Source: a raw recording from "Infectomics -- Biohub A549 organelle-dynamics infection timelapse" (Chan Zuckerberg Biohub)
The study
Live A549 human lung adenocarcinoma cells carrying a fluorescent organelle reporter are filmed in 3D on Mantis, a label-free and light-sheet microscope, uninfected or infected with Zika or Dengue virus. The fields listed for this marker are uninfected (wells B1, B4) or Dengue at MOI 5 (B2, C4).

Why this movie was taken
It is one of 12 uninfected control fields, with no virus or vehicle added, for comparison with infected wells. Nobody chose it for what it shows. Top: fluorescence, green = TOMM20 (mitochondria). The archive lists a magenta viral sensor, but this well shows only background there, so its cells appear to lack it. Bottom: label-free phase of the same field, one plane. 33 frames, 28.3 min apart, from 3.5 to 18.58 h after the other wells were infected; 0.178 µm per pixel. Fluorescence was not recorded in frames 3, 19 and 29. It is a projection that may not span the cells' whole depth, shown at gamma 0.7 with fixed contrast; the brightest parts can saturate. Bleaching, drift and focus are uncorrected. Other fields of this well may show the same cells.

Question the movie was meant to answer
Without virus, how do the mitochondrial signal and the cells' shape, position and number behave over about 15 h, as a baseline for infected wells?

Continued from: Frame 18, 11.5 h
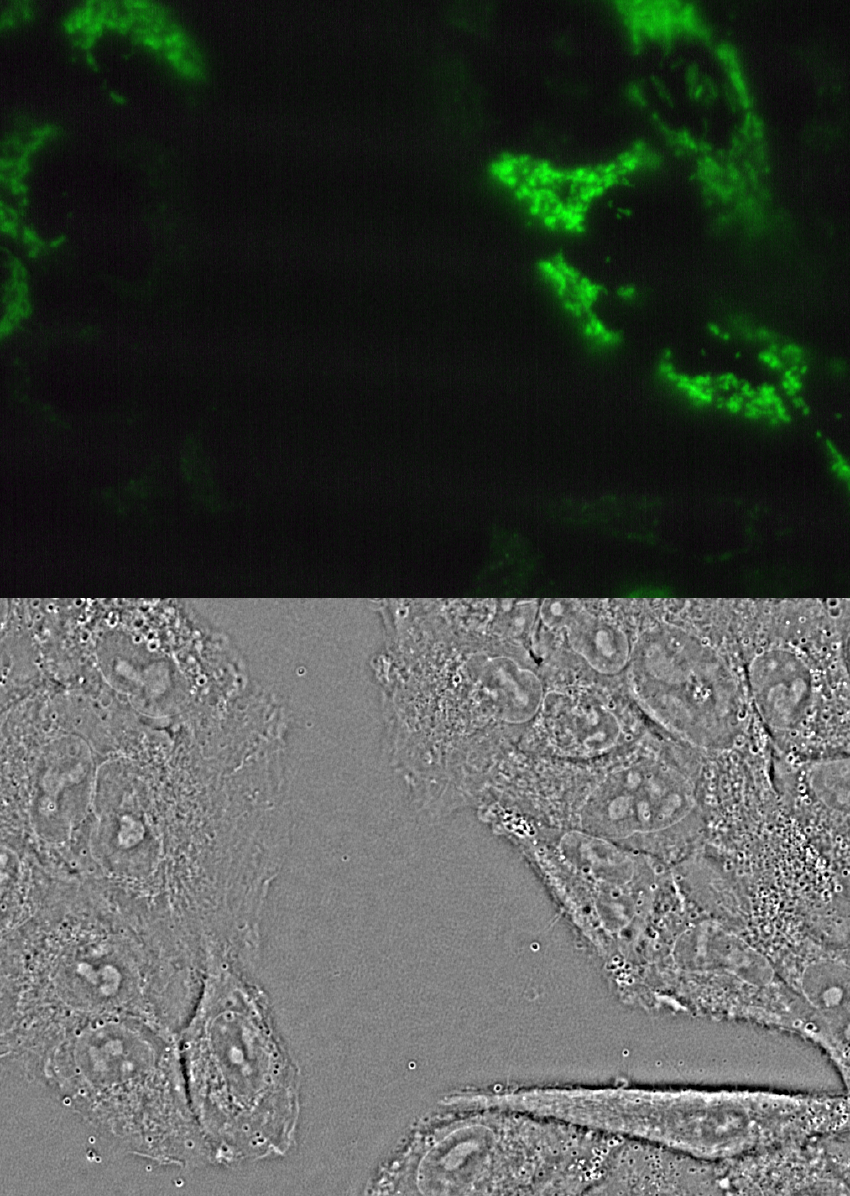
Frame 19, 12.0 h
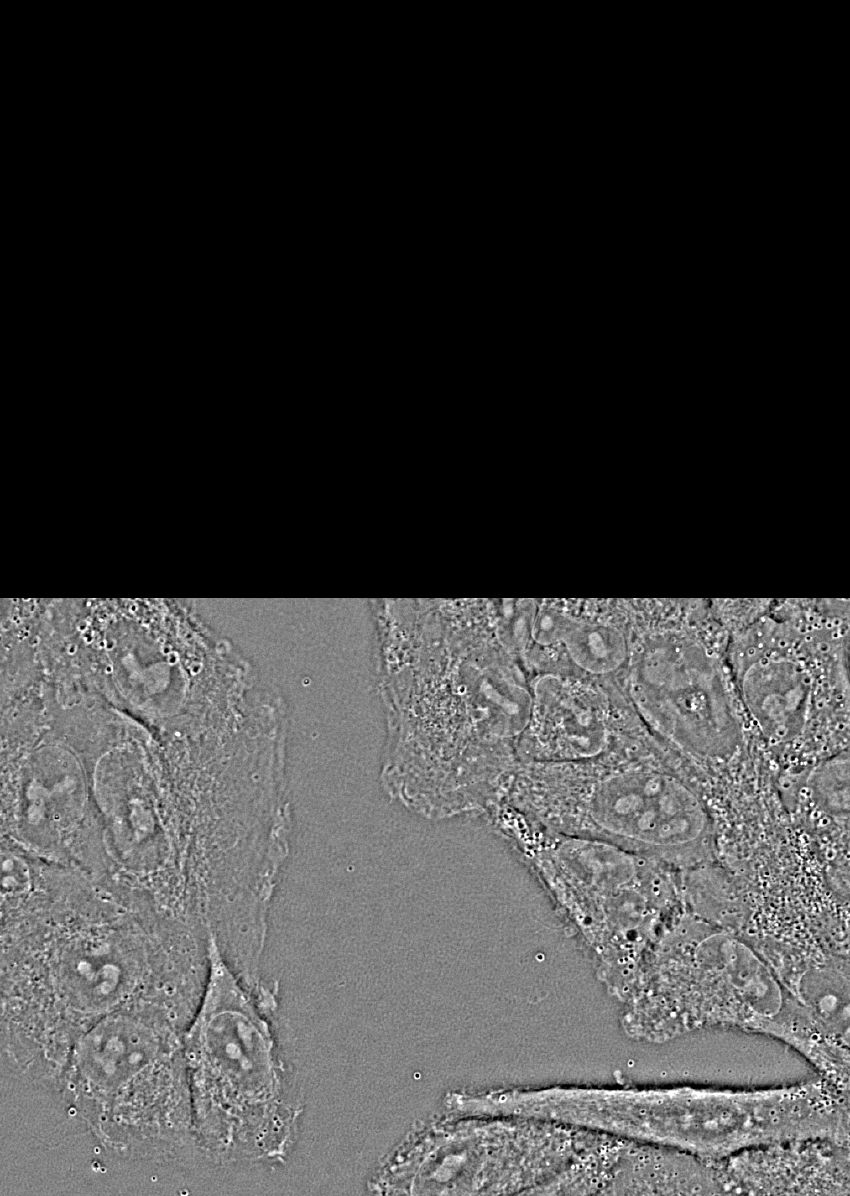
Uninfected cells at the free edges keep crawling and reshaping without any visible division or death. TOMM20 was not recorded here, so the mitochondrial regathering seen at 11.5 h cannot be followed.

The right island's upper-left lamella pushes its lower corner outward by about 5 µm after allowing for field drift. Its faint, ragged margin becomes a rounded, ruffled front, consistent with branched-actin protrusion anchored by new adhesions, although a focus change may sharpen it. This continues the advance resumed by 11.5 h.

Farther down, the two margins join along a few more micrometres at the right of the gap, so the contact there persists and extends. The spindle cell stays taut and elongated.

In the left island, the lower edge cell draws its upper end into a point while the lamella above reaches down beside it. Crowding by that neighbour or the cell's own contraction could cause this; its intact nucleus and prominent nucleoli argue against mitotic rounding.

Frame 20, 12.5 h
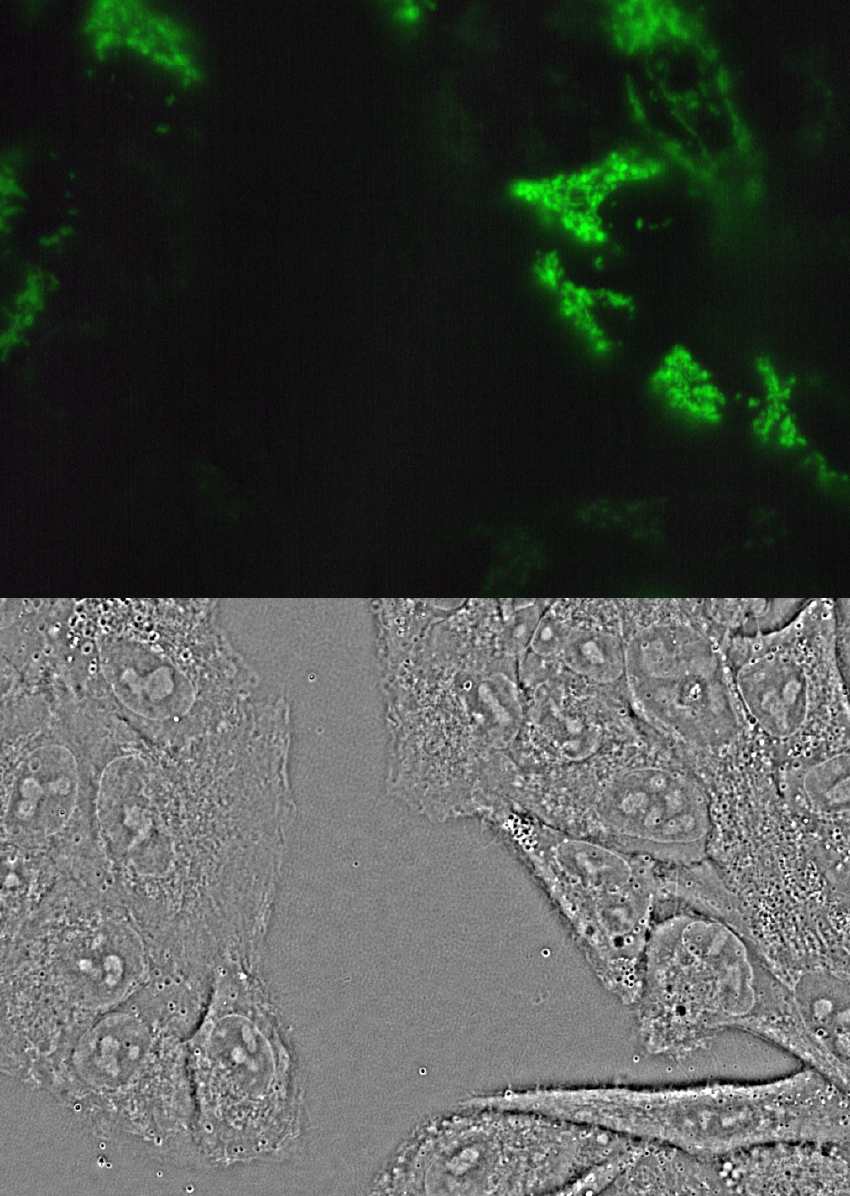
The lower edge daughter contracts and partly separates from its neighbours. Spread with faint borders at 12.0 h, it is now a compact cell with a thick, curved rim and a dark cleft along its sister, probably because actomyosin tension has outweighed adhesion. Mitosis is unlikely: a nuclear outline and nucleoli remain, and the cell divided under 6 h ago.

The sharper borders now separate the two neighbouring sets of mitochondria clearly. This daughter's TOMM20 is a dense patch on the free-edge side of its nucleus, while the right-hand neighbour's cluster lies beyond its inner border and trails along the strip of cytoplasm leading to the gap's junction. Contraction has therefore compacted the daughter's mitochondria without moving them off the side they have kept since it divided. The bright cell above keeps its mitochondria toward the margin, now as a wedge pointing at the notch.

In the left island, the pointed edge cell blunts and widens, so that shape was reversible.

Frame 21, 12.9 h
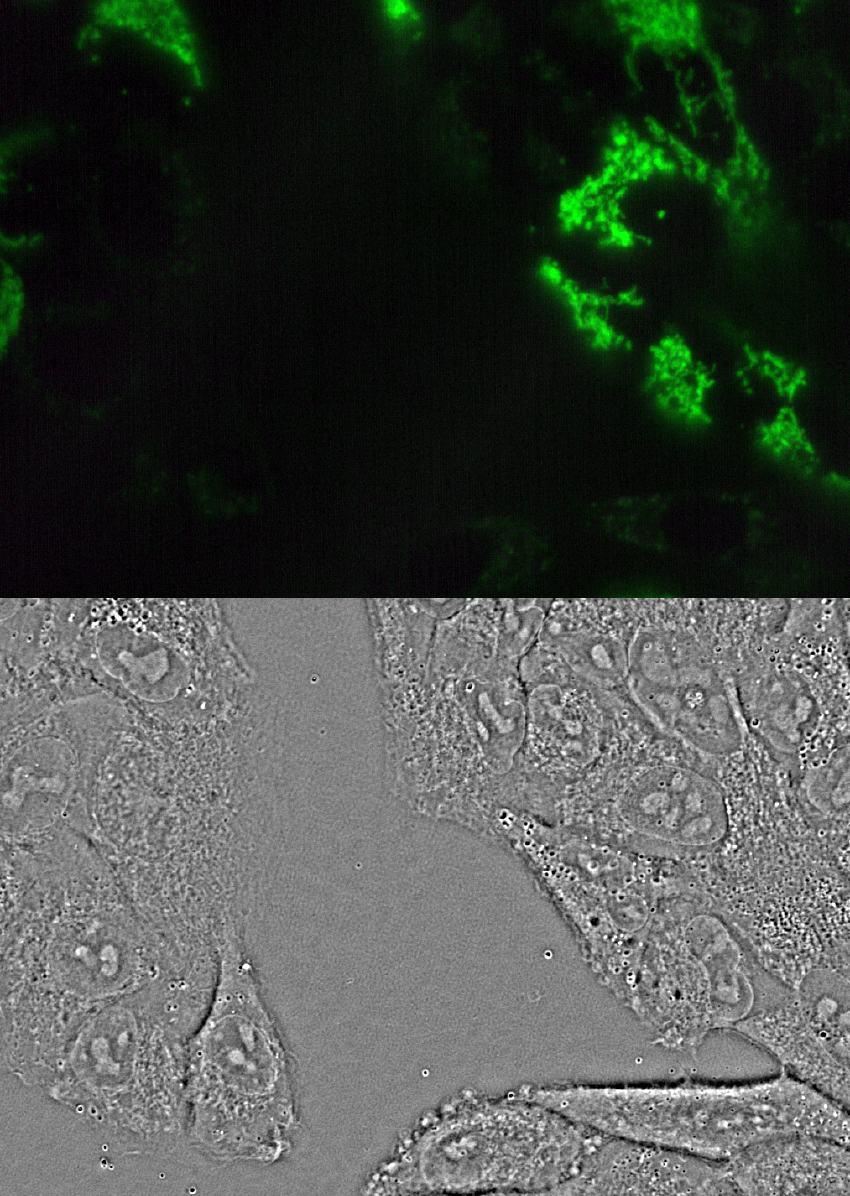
The lower edge daughter relaxes and spreads again, so its contraction at 12.5 h was a brief cycle: the thick rim and dark cleft along its sister have gone, and its lower end now reaches into the gap as a small ruffled point. Its mitochondria stay beside the nucleus, so they followed the shape change without losing their polarity.

The right-hand neighbour broadens its cytoplasm down to the opposite margin, closing about 4 µm more of the gap. Its TOMM20 cluster separates into short threads above and a denser patch in the spreading region, probably carried there by microtubules or by the spreading itself. The bright cell above withdraws its mitochondrial wedge about 7 µm from the notch, back to a crescent beside the nucleus, so that extension was temporary. The fluorescence background falls abruptly across the whole field here, so the sharper contrast is not a biological change.

Below, the spindle cell pulls in its left tip by roughly 9 µm, consistent with tension overcoming adhesion, while the neighbouring cell's margin becomes more heavily beaded. In the left island, the edge cell tapers again, and the lamella-bearing cell above it has lost its nucleoli and turned granular, fitting prophase. No cell has rounded and no death is visible.

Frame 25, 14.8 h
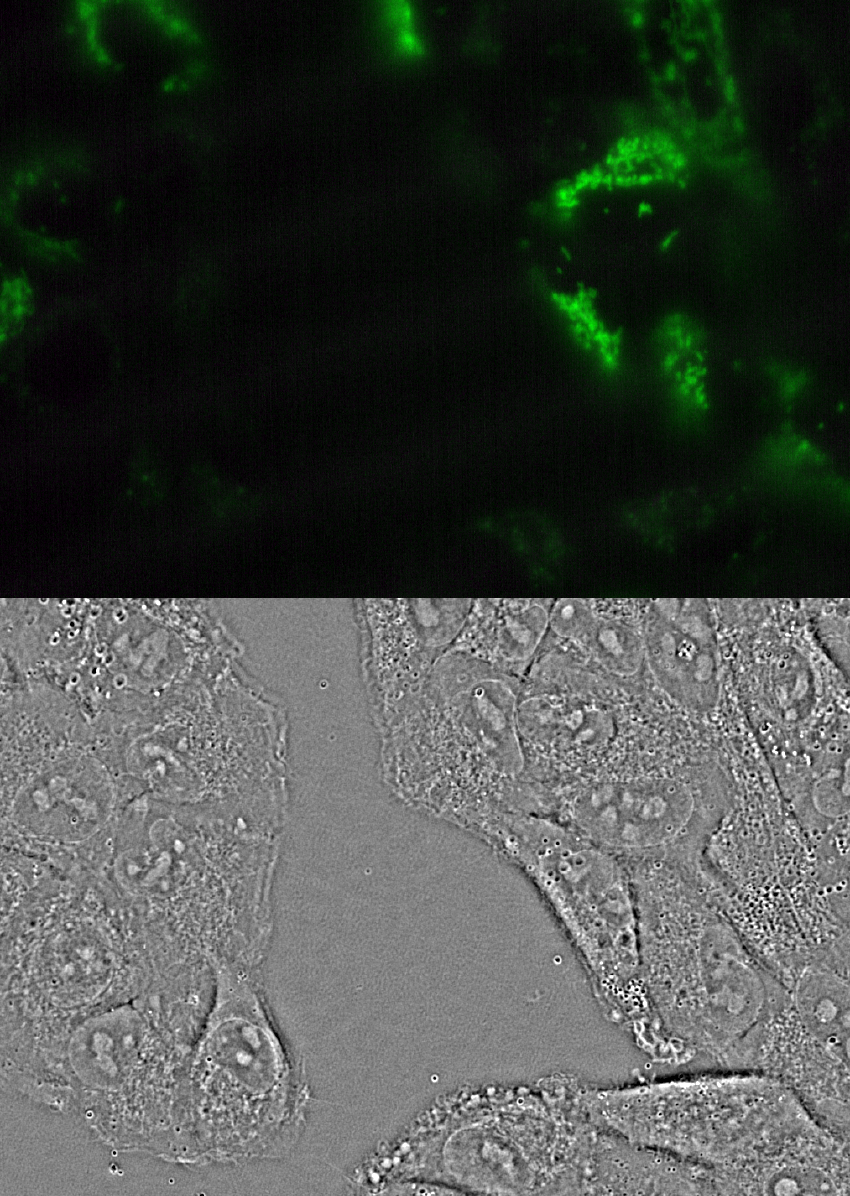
A fifth cell divides, this time the lamella-bearing cell at the free edge of the left island that looked prophase at 12.9 h. By 13.4 h it is a tall oval with a plate-like band across its middle, probably metaphase chromosomes, tethered by radiating retraction fibres; by 13.9 h it is flat again. Two nuclei with nucleoli share its former area by 14.8 h, with a broad new lamella facing the gap, so rounding, division and respreading took about an hour. In other epithelial cells, daughters respread along such fibres into the mother's footprint [PMC7614879], which probably happens here. TOMM20 is too dim there to judge mitochondrial sharing.

In the right island, the bright cell's nucleus moves about 7–9 µm toward the free margin, and its mitochondria end up along the nucleus's upper side. Nuclear movement therefore probably helped displace them. The upper edge daughter contracts into a ruffled tip, reopening a cleft beside its sister, while the sister broadens and the gap closes roughly 5–10 µm further. Blurring of the right-hand neighbour's mitochondria suggests defocus rather than loss.

The left bottom-edge cell contracts into a smooth, thick-rimmed oval by 13.9 h and is spread and beaded again by 14.8 h with one nucleus, so this was not a division.

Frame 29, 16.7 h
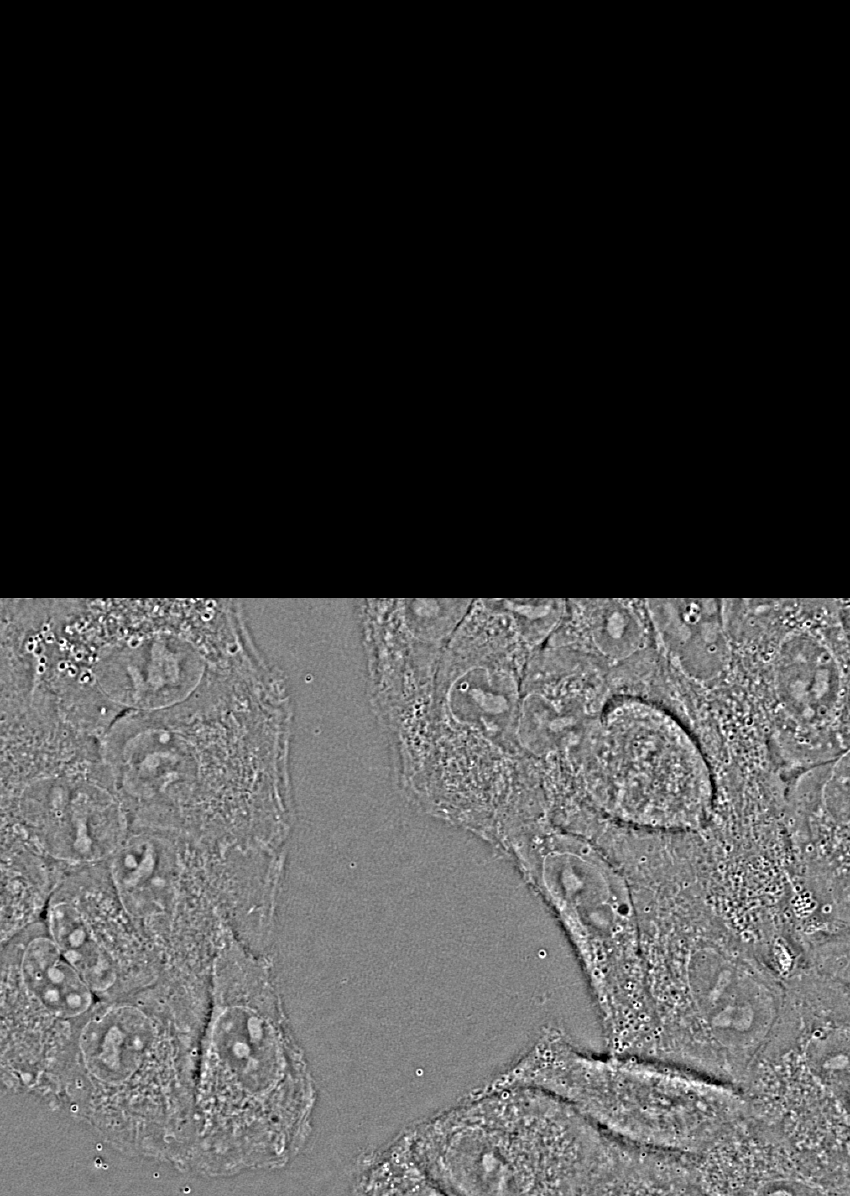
The left island completes another division, the sixth in view, and the bright right-hand cell probably starts a seventh. The left cell still shows small nucleoli at 14.8 h. It has rounded by 15.3 h, with separate dense patches inside that may be chromosomes in mitosis, and two daughters sit side by side by 15.8 h; by 16.7 h both have small nuclei with nucleoli, so they are back in interphase. Its TOMM20 is too dim to show how mitochondria were shared.

The bright cell keeps visible nucleoli until 15.8 h, loses their clarity by 16.2 h, then contracts into a granular oval by 16.7 h, fitting prophase and mitotic rounding. Its mitochondria spread from the cap into an incomplete ring around the nucleus by 16.2 h, so their polarity relaxes before rounding; early cytoskeletal remodelling could cause this. Without TOMM20 at 16.7 h, fragmentation cannot be tested.

The upper edge daughter's ruffled tip becomes a taut arm meeting the lower margin, probably under actomyosin tension. The right-hand neighbour's mitochondria sharpen again, supporting defocus at 14.8 h.

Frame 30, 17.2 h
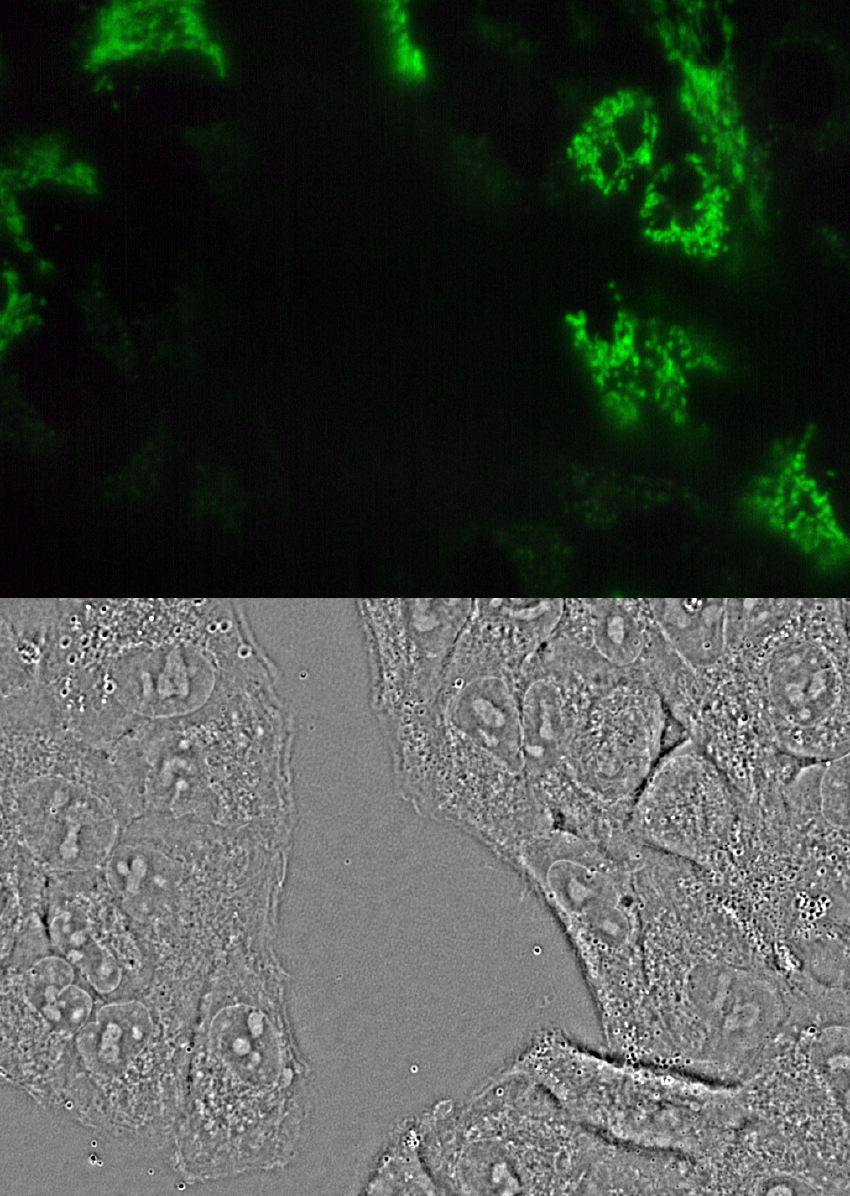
The bright right-hand cell has divided, confirming that its contraction at 16.7 h was mitotic rounding. Anaphase and most of furrowing fit within 28 min: two daughters now lie obliquely, separated by a sharp border with a small open cleft at one end. They are already fairly flat, with granular interiors and no clear nucleoli, fitting late mitotic exit.

TOMM20 rings a dark centre in each daughter, probably the re-forming nucleus, in broadly similar amounts. Many pieces are short and separate, as at 6.8 h, although a thin branched thread crosses the upper ring, so fragmentation is incomplete or refusion has begun. The mother's incomplete ring, heaviest on the upper side of its nucleus at 16.2 h, has become two perinuclear sets, the lower denser on the side away from its sister. This probably reflects redistribution during mitosis, then exclusion of mitochondria by the spindle and chromosomes.

The upper edge daughter's arm still spans to the lower margin. In the left island, the lower edge cell relaxes: the dark cleft beside it fades as it spreads against its neighbour.

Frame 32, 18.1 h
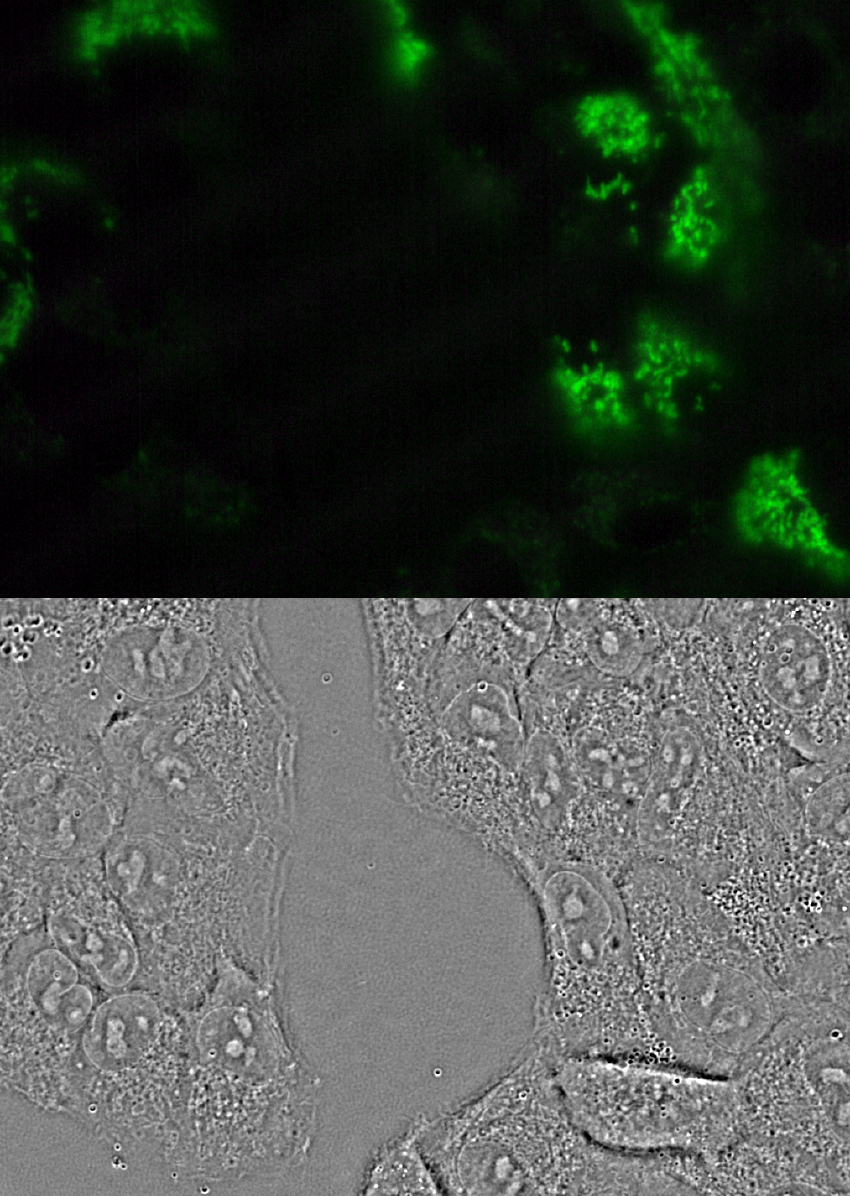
The bright cell's two daughters re-enter interphase and rejoin the sheet. By 18.1 h they have neighbouring nuclei with clear nucleoli, and the cleft between them has closed. Their mitochondria gain polarity in steps: at 17.6 h TOMM20 forms dense patches plus longer threads curving around the nuclei, which supports the refusion suggested at 17.2 h. By 18.1 h most lies in a compact cluster beside each nucleus, broadly away from the sister, with a few pieces left across the upper daughter's nucleus. Microtubule transport toward centrosomes inherited from opposite spindle poles could explain this; the shorter-looking pieces may be defocus.

The edge daughter's arm broadens and its contact with the lower margin extends by about 9 µm, making the gap's end a smooth concave edge, perhaps under an actomyosin cable. Its mitochondria withdraw from beside the nucleus into the cytoplasm near this junction. The cell below shortens and thickens, with no clear nucleoli; contraction and early mitotic rounding both remain possible.

